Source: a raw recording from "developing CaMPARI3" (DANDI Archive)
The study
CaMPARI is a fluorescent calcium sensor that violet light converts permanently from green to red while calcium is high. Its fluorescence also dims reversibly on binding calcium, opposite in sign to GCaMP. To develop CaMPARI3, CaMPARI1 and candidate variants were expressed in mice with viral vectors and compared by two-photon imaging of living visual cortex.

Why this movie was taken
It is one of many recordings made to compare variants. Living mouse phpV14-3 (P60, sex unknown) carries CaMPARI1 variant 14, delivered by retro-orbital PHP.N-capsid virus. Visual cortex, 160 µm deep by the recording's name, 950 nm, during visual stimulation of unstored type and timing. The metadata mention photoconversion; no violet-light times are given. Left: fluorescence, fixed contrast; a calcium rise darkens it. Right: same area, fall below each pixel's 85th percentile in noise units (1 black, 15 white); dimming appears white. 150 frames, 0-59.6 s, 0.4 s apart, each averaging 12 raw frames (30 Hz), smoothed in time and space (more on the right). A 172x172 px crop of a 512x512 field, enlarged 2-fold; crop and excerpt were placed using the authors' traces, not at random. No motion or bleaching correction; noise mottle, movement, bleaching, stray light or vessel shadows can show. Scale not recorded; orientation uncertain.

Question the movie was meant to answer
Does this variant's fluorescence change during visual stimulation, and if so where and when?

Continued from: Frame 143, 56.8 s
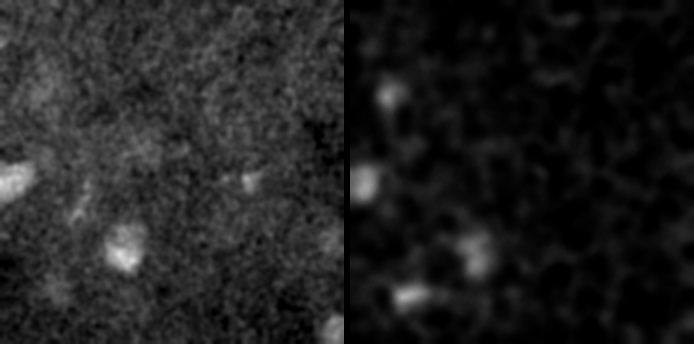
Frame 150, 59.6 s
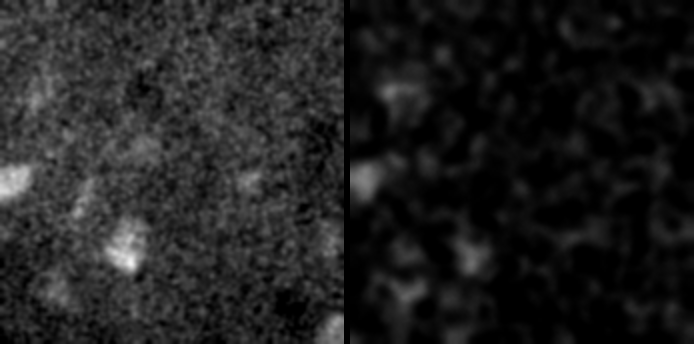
The local group and upper cell recover only partly from their latest dimming, then stall as the recording ends. All four lose map signal from 56.8 to 58.4 s, as expected if pumps and exchangers clear calcium and the sensor releases it, and by then each has regained about half to two thirds of its loss. The lower bright soma now fades from the map too, while the edge soma keeps the strongest remnant. The reversed order I inferred therefore holds at most for when recovery started.

From 58.8 s the edge and lower somata dim slightly again as mottle returns across the field. Renewed calcium entry is possible, but noise or movement could explain this small rebound: the upper cell becomes more compact, the small soma's remnant is a crescent, and smoothing has fewer frames to average at the end.

Across the minute, this variant probably reported one clearly local and largely reversible calcium rise, at about 31 to 39 s. A second strong dimming of the same cells, at about 53 to 58 s, rode on the largest field-wide fall of the recording and was still incomplete in its recovery. A smaller dip in the edge soma came near 46 s. Without stimulus times, visual locking remains unproven.

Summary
Firing visual neurons admit calcium through voltage-gated channels. This CaMPARI1 variant dims as it binds calcium, then brightens as pumps and exchangers clear the ion. For the first 30 s the somata stayed near baseline, while the whole tissue dimmed weakly at about 6-9, 16-18 and 23-25 s. From about 31 s, the lower bright soma, edge soma and small soma dimmed together with the neuropil between them, while the far side of the field stayed near baseline. The somata were dimmest at about 34-35 s. The upper cell dimmed late, near 37 s, as field-wide dimming returned at about 35-39 s. By 39.6 s the edge and small somata had nearly recovered and the lower soma had regained about four fifths of its loss. The edge soma dipped modestly again near 46 s. From 48.8 s the whole field dimmed, recovered only partly, then fell to its lowest level of the recording at about 54.8 s. The edge, small and upper cells dimmed strongly beyond it at about 55 s, and the lower soma less. They had regained about half to two thirds of this loss by 58.4 s. Local calcium rises probably explain the first event and part of the second, with some focus change or movement mixed in.

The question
The movie answers this partly. The variant's fluorescence did change during the recording: three neighbouring cells dimmed and largely recovered at about 31-39.6 s, and dimmed again from 53.6 s with partial recovery by 58.4 s. The frame at 32.0 s shows the early local dimming, 33.2 s its near-peak, 39.6 s its recovery and 55.2 s the second event near its peak. Local selectivity and recovery in the first event favour reversible calcium sensing over bleaching or photoconversion, but movement is uncorrected. The second event is weaker evidence, because cells outside the group and the whole neuropil fell with it. Stimulus times are missing, so the movie cannot show that vision caused either event. The crop and excerpt were also chosen using activity traces, so this says nothing about how often cells respond.

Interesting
1. The same neighbours dimmed twice in different proportions: the edge soma fell almost as far both times, the lower soma only about two thirds as far the second time, and the upper cell dimmed late and weakly at first but strongly and in step the second time. They may share input whose strength varies. I am moderately confident in the recurrence, less in the proportions, because the second event sat on a field-wide fall. Repeated, timed stimuli with motion correction would test both.

2. Dimming recurred across the field at irregular intervals, sometimes without a strong somatic response, and deepened late in the recording. A shallower recording from the same mouse also shows repeated field-wide falls, several with strong dimming of a bright soma. Neuropil activity in mouse visual cortex can be driven by vision and be coherent across the cortical surface [PMC5519560], so a population calcium signal is plausible, but blood volume, movement or excitation could also produce it. Confidence in a calcium cause is low. Recording pupil size and running alongside a calcium-insensitive fluorophore and a vessel dye would separate these.

3. The first somatic event built over about two to three seconds and took several more to clear, with the edge soma recovering about a second late and the lower soma keeping a small deficit afterwards. Prolonged firing or slow sensor kinetics could explain this: the parent CaMPARI1 is described as having slow kinetics [PMC6202339], though this variant may differ, and smoothing lengthens the event. Confidence in cell differences is low. Recording spikes from one cell while imaging unsmoothed frames would distinguish them.

